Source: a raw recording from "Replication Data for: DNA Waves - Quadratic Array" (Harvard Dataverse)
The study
Cell-free polymer biophysics. Solutions of purified, fluorescently stained DNA are pushed by pressure through a microfluidic channel holding a square array of fixed micropillars. DNA length, concentration, buffer and pressure vary between recordings. Nothing is alive or enzymatically active.

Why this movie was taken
It is one pressure condition in the collection, not chosen for what it shows, and may be uneventful. Phage lambda DNA (48.5 kbp), 50 ng/µL in 0.2x TE, nominal 3000 mbar; when pressure was switched on or off is unknown. Single-panel widefield fluorescence, 10x, mid-array (inferred from file name). Grey is DNA-bound dye (YOYO-1 per the paper); brightness roughly follows local DNA amount and illumination. The dark lattice is pillars (pitch about 18 µm); walls are also dark. About 1.60 µm/pixel (inferred), field about 819 µm. 225 consecutive raw frames, 21.0 ms apart, exposure 19 ms, 12.63 to 17.35 s of a 30 s recording. No scale bar or clock. Contrast is fixed within this movie but not comparable between movies; gamma 0.8. Single molecules are not resolved, flow direction is not recorded, and fluid can pass several pillars between frames.

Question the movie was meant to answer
How is DNA fluorescence distributed across the array, and does it change over time, at this pressure?

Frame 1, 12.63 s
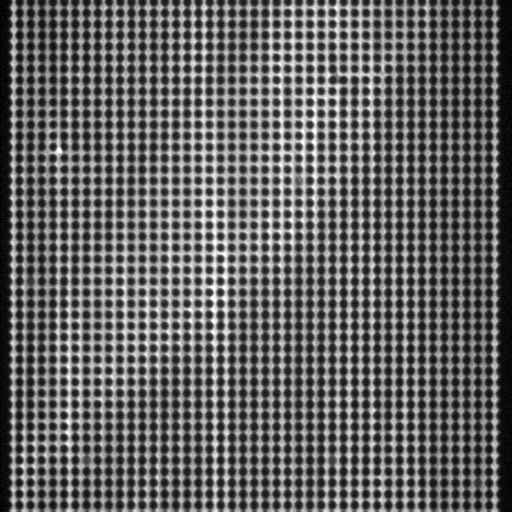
The system is a solution of lambda DNA, long flexible polyelectrolyte coils stained with YOYO-1, in a square array of fixed pillars. Each molecule is about 16 µm long when fully extended (somewhat longer with intercalated dye), close to one pillar pitch, but coils to a micrometre or so at rest. In 0.2x TE, weak charge screening swells the coils, so at 50 ng/µL they probably crowd or overlap. When pressure drives such a solution, constrictions between pillars can stretch the chains, and their recoil stores elastic stress that can destabilise flow even with negligible inertia. The recording asks whether DNA stays evenly spread at a nominal 3000 mbar.

It is already uneven. Across much of the array, DNA occupies lanes parallel to the side walls, while the gaps between successive pillars in a column are dimmer, probably DNA-poor wakes if flow runs along the lanes. In a broad oblique zone crossing many columns, DNA also fills those gaps, joining lanes into a grid, and several lanes there are DNA-rich. Such order over tens of pillars suggests collective redistribution under flow, though one frame cannot show motion or exclude a residual pattern. A compact bright spot near one wall is perhaps aggregated or snagged DNA.

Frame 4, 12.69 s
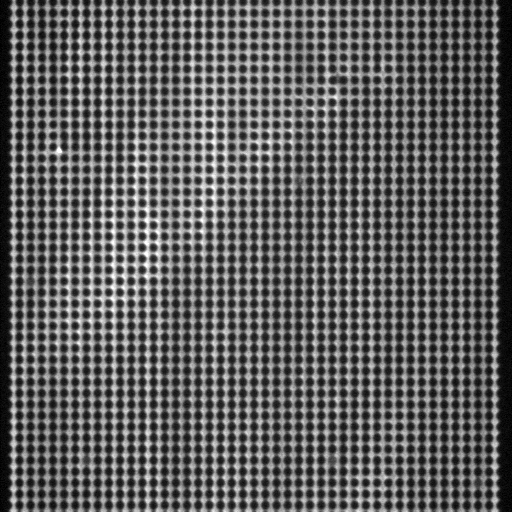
The DNA is redistributing collectively within tens of milliseconds, so the earlier possibility of a residual pattern can be dropped. The sharp, DNA-rich edge of the oblique zone moves steadily along the lanes, roughly three pillar rows per frame, or about 2-3 mm/s. Behind it, gaps between successive pillars in a column lose DNA and the grid reverts to lanes. The DNA-richest lane segments change too: those in mid-array fade, and others brighten along the edge nearer the side wall where the bright spot sits.

Diffusion is far too slow to move lambda DNA over this distance, so advection or a travelling flow disturbance must be responsible. Probably stretched, interacting chains couple neighbouring pores elastically, and the edge marks where they switch between filling and leaving the pillar wakes. Pattern speed need not be fluid speed, and flow direction remains unknown.

The compact spot stays put, favouring DNA stuck to a pillar. The zone's far end also lingers near a fixed dark gap, perhaps a blockage that helps anchor it.

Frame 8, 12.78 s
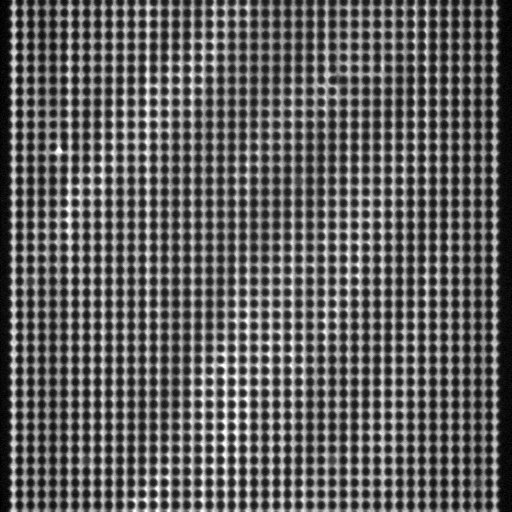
The disturbance is repeating: one DNA-filled zone travels on while a second builds behind it, so the redistribution looks like a train of waves rather than a single front. The first zone's rear edge keeps moving along the lanes in the same direction at about the same speed, and the zone is now a narrower, fainter oblique band. Behind it, pores hold DNA in lanes with poor wakes.

In mid-array, the second zone appears with a similar tilt. Several lanes there become DNA-rich first; then DNA fills the gaps between successive pillars. It trails by roughly 30 to 35 pillar rows, suggesting recurrence about every 0.2 s if it moves equally fast. Stretched chains probably store stress, switch where they sit around pillars, and then relax, with neighbouring pores coupled.

The first zone has pulled away from the fixed dark gap, leaving only a small grid patch beside it. That weakens my idea that this gap anchors the zone; it more likely disturbs flow locally.

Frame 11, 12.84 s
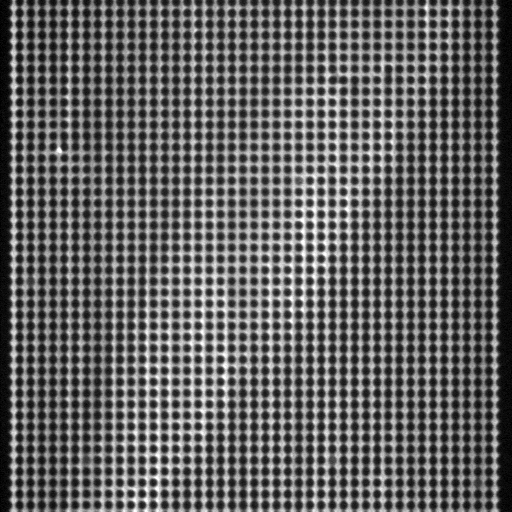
The second DNA-rich zone has matured into a broad oblique wave as the first dwindles to a few faint lanes near the stuck bright spot, which strengthens the case for a repeating disturbance. The zone's two sides travel differently. Ahead, DNA fills the gaps between successive pillars along a diffuse front that runs at roughly six rows per frame, until most mid-array pores form a grid. Behind, DNA leaves those gaps along a sharper edge that advances about three rows per frame, as the first zone's did, with the DNA-richest lanes close to it. Because the front spreads faster than the rear follows, the zone is widening.

A single pore fills about as quickly as it later empties, within one or two frames, so the diffuse front does not show stress building slowly in each pore. More likely the fast front passes the filled state quickly from pore to pore, and a slower disturbance clears it; stretched chains or uneven DNA supply could drive either. The fixed dark gap stays only about half as bright as neighbouring gaps even inside the zone, so it is probably a partial blockage between two pillars rather than a wake that comes and goes.

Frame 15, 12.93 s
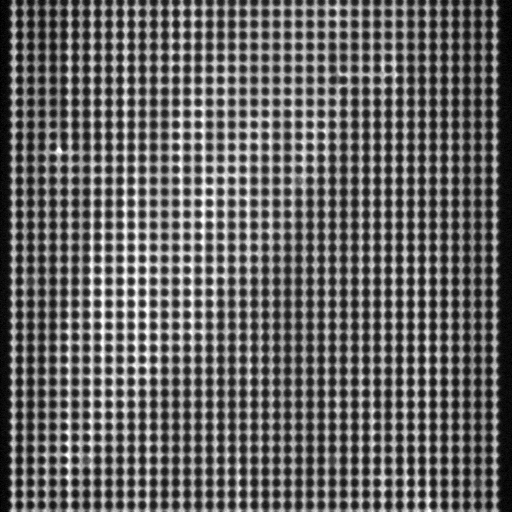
The second wave is now sweeping toward the wall with the stuck spot, and its rear still releases DNA from the pillar wakes at about three rows per frame. Two speeds are present. The wave's DNA-rich flank keeps pace with its rear, but brighter and dimmer stretches within single lanes cross the whole field in one to two frames, roughly 25 to 30 rows per frame or 20 to 25 mm/s, in the same direction. Those stretches are probably DNA carried by the fluid, so the wave moves with the flow at about a tenth of its speed, and fresh DNA keeps passing through it.

Behind the rear, some mid-array lanes are dim and blurred, so a depleted trough follows the rich zone. The slow edge therefore cannot simply be pushing one parcel of DNA ahead of it; local accumulation, elastic stress release or both remain possible.

By the fixed defect, a small grid patch again outlasts the wave, so this site repeatedly delays wake emptying. A faint DNA-poor streak extends from the stuck spot in the wave's direction, as a lee wake would if flow runs that way. Near the opposite wall, a small DNA-filled patch has stayed in place since the first frame, so it probably marks another local irregularity rather than a third wave.

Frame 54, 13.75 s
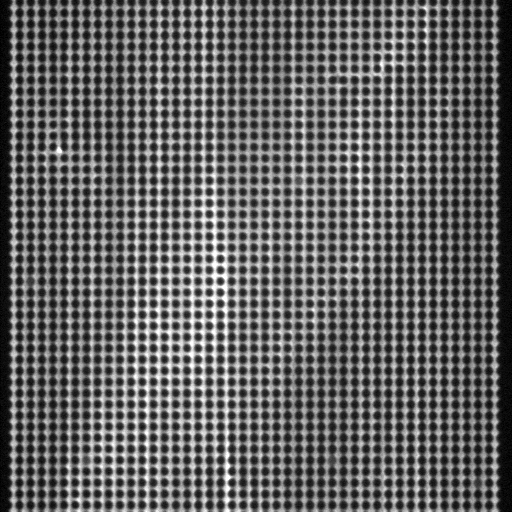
The DNA waves neither died out nor settled into a stationary pattern over these 0.8 s, so the array is probably in a sustained oscillating state. The wave now crossing has the same oblique tilt and direction. Broad fillings returned after 0.23 to 0.32 s, averaging about 0.28 s, slower than my earlier 0.2 s estimate.

The cycle is not exact. This wave has two rich flanks, one in mid-array and one toward the opposite wall, joined by a paler grid, and an intermediate band formed and faded before it matured. Its DNA-rich lanes lie several columns farther from the stuck spot than at 12.93 s, but the wave is at an earlier stage and its rich core is already moving toward that spot as the oblique edge advances. The two moments therefore do not show that different lanes were chosen.

The latest wave grew from the side near the opposite wall, spreading far beyond the small fixed patch there. Fronts ran about four to six rows per frame and rear edges about three to four, so pores fill over a widening zone before their wakes empty.

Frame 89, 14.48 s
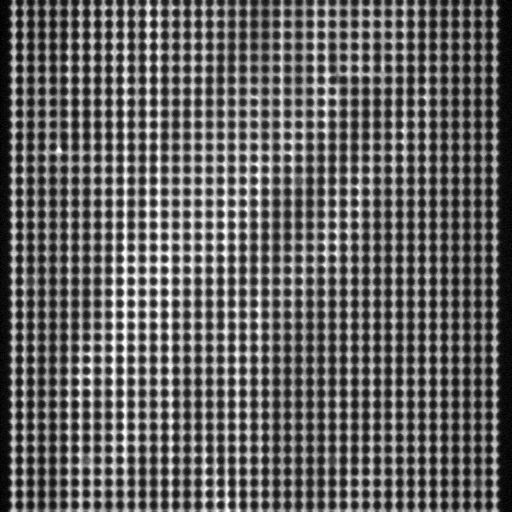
The array is still in the same oscillating state: DNA-rich waves keep travelling in the same direction with the same oblique tilt, neither damping nor locking into place. In the latest cycle, a wave built toward the opposite wall while the preceding one shrank to a thin band on the stuck-spot side. A dense mid-array patch then came in behind and widened toward the stuck spot. Similar phases returned after about 0.29 s; broad fillings since the start have come 0.23 to 0.36 s apart, about 0.3 s on average.

The richest lanes change within a wave as well as between waves. Differences between neighbouring lanes fade within three or four frames, far sooner than the next wave arrives, as expected if flow renews the DNA in each lane. This supports a fluctuating supply of DNA to the lanes rather than rich lanes fixed by pillar defects.

Dim, blurred troughs beside the dense patch travel with it. Paler pores nearby also fill their wakes, so wake filling does not require high local DNA. Probably, stretched chains alter the flow around pillars, while advection separately concentrates or depletes DNA. Out-of-focus DNA could exaggerate the blur.

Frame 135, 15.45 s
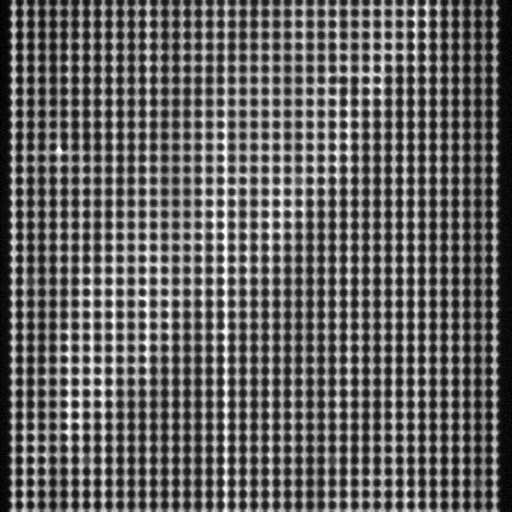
The array is still in its sustained, irregular oscillating state, now about 1 s further on: DNA-rich waves keep the same tilt and direction, and rear edges still empty pillar wakes at roughly three rows per frame. Broad, sharp-backed waves recurred 0.29 s apart, but narrower, weaker bands formed and faded between them. My single period therefore describes the return of the large waves, not of every band. Probably the stretched chains often build up stress in patches that only sometimes couple across enough pores to form one broad wave.

The present wave reaches across most of the channel, with its DNA spread more evenly than in the dense patch at 14.48 s. One mid-array lane is the exception: it stays DNA-rich far behind the rear edge, although neighbouring wakes have emptied. This strengthens the separation between DNA concentration and wake filling. Lanes close to it were also rich one cycle earlier but weakened in between, so a local or upstream bias may favour that path without fixing it.

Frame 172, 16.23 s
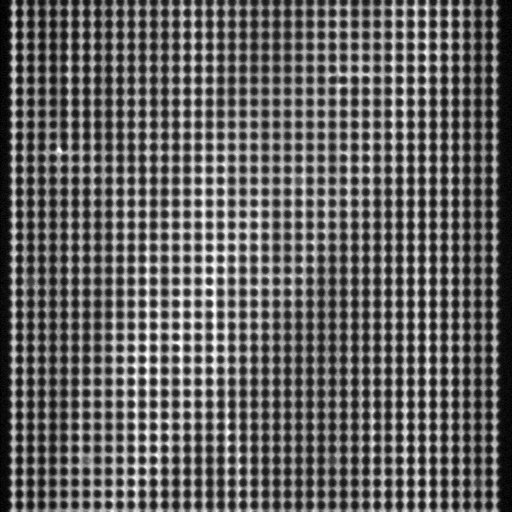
The array is still in the same sustained, irregular oscillating state, with no sign of damping, locking in place or general DNA loss. Broad waves with the same tilt and direction returned after about 0.29 s, and rear edges still cleared pillar wakes at about three rows per frame.

One local change is permanent so far. A short DNA-bright strand, fixed beside the pillars about four columns from the defect since the start, vanished within one frame at about 15.49 s and has not returned; gaps next to it now hold less DNA. It was probably snagged DNA that tore loose or broke under the flow, yet the waves continued unchanged, so they did not depend on it.

Neighbouring disturbances seem able to join. While the last large wave shrank toward the stuck-spot side, a weak band formed beside the fixed defect, with a dim trough separating it from the next large wave. DNA then filled most wakes across that trough, leaving one broad wave with a dense core and a paler grid toward the opposite wall. This fits patches of stretched chains coupling across pores, though advection merging uneven DNA could look similar.

The exceptional lane of 15.45 s no longer stands out, but DNA-rich segments recurred on or beside its path, which supports a loose local or upstream bias.

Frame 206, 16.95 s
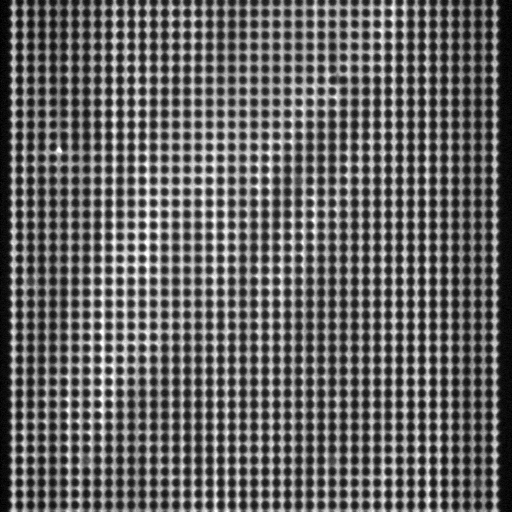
The array remains in the same sustained, irregular oscillating state after another 0.7 s. DNA-rich waves keep their direction and oblique tilt, rear edges still empty pillar wakes at about three rows per frame, and broad waves return after about 0.3 s.

The latest cycle adds a clue to the weaker bands. A group of mid-array lanes stayed DNA-rich after one wave's rear had cleared the wakes, and a narrower band then filled wakes along those lanes. Some remained slightly rich while that band shrank, and the next broad wave began partly there. Flow replaces the DNA in a lane across this field within one or two frames, so richness lasting 0.1 s or more is probably fed from upstream rather than left over from the previous wave. A rich supply may favour new bands, perhaps because more overlapping chains store stress sooner. It is not required, since paler DNA also filled a dim trough and joined that wave to a band toward the opposite wall.

The present wave is richest toward the stuck-spot side, with a short DNA-rich band trailing its rear.

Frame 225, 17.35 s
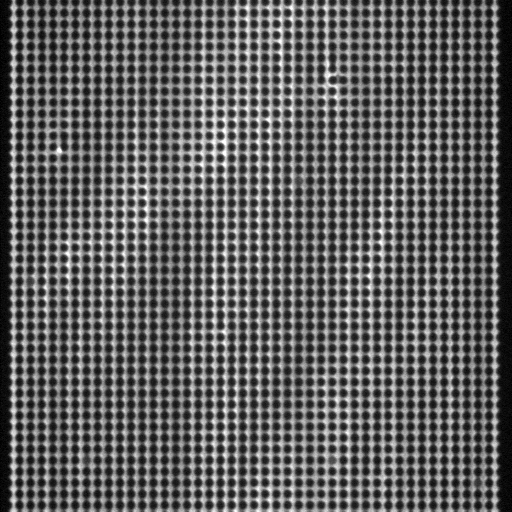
The array ends this sequence still oscillating irregularly. After the 16.95 s wave narrowed, a dense mid-array patch grew, spread toward the stuck-spot side and joined a paler grid reaching the opposite wall. A similar broad wave was back after about 0.3 s. By the current frame its rear has emptied most wakes, leaving a narrow oblique band, while weaker bands fill wakes behind it toward the opposite wall.

The dense patch arose along mid-array lanes that were already DNA-rich, and lanes on or near the same path are rich again behind the present rear. Because flow renews lane DNA within about two frames, this points to a recurring upstream or local supply bias rather than leftover DNA. A depleted trough beside them shows that the concentration is uneven across lanes as well as along them.

DNA now rims the pillars beside the fixed defect, as it briefly did behind an earlier rear at 13.03 s, while the dark gap itself stays dark. Chains have probably gathered there for a moment where the blockage diverts flow. Overall, DNA fluorescence is uneven and keeps redistributing; stress-coupled chains remain a plausible cause, not one demonstrated here.

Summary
Pressure drives long, flexible lambda DNA through a pillar array. Chains probably stretch at constrictions, recoil and, where crowded, affect neighbouring pores. DNA alternated between two arrangements: lanes with dim gaps between successive pillars (probable wakes; dead zones with vortices in similar arrays, PMC10893274), and a grid with those gaps filled.

At 12.63 s an oblique, DNA-filled zone already crossed the array. By 12.69 s its rear edge was advancing along the lanes at about three pillar rows per frame, roughly 2.6 mm/s. A second zone followed at 12.78 s and matured by 12.84 s, with a fast, diffuse front and a slower, sharper rear. Brightness in single lanes ran the same way at about 22 mm/s, so flow probably does too, nearly ten times faster than the waves. Broad waves kept the same tilt and direction, returning about every 0.3 s (0.23 to 0.36 s), with weaker bands and depleted troughs between. At about 15.49 s a snagged strand near the fixed defect vanished without altering the waves. At 17.35 s narrow bands still crossed the array, so the system neither settled nor damped. Elastic stress coupled between pores is a plausible driver, but it was not measured.

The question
DNA fluorescence is uneven, and it changes continually. Travelling oblique zones carry DNA-filled wakes and often DNA-rich lanes, separated by lane-only or depleted regions. Comparing 12.63 with 12.84 s shows one zone replaced by another; 17.35 s shows several narrower bands. Single intervals vary, but wake filling stays correlated over at least four returns of about 0.3 s, so the rhythm is noisy rather than random. Filling weakens before the waves reach the downstream corner on the stuck-spot side.

In recordings of the same field at 2000 and 1500 mbar, oblique waves were slower and recurred less regularly; lane speed rose nearly in proportion to pressure, as expected for DNA carried by flow. The movie answers clearly for these 4.7 s, but onset, the rest of the recording and absolute concentration are unknown, and flow direction is inferred. It cannot establish cause.

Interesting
1. Filling fronts run at about five rows per frame and rear edges at about three, so zones widen, yet a single pore fills and empties equally fast. The asymmetry therefore lies in how the two changes spread, not in slow build-up and fast release within each pore. I am confident of this at 21 ms resolution, not of the cause. Faster imaging of tracer beads, and shorter DNA at matched viscosity, would help.

2. Wake filling and DNA concentration partly separate: paler regions form grids, while some lanes stay rich after neighbouring wakes empty. Flow renews lane DNA within about two frames, so lasting richness probably comes from upstream supply. I am moderately confident, because out-of-focus light contributes. Confocal imaging with sparse, differently labelled DNA could test it.

3. Wakes beside the fixed defect repeatedly empty late, and DNA briefly rims its pillars at 13.03 and 17.35 s while its gap stays dark. A partial blockage may divert flow or trap chains. I am fairly sure of the delay and unsure of trapping. Arrays with deliberate missing or misshapen pillars could test this; gel sizing of DNA collected before and after passage would show whether chains break.

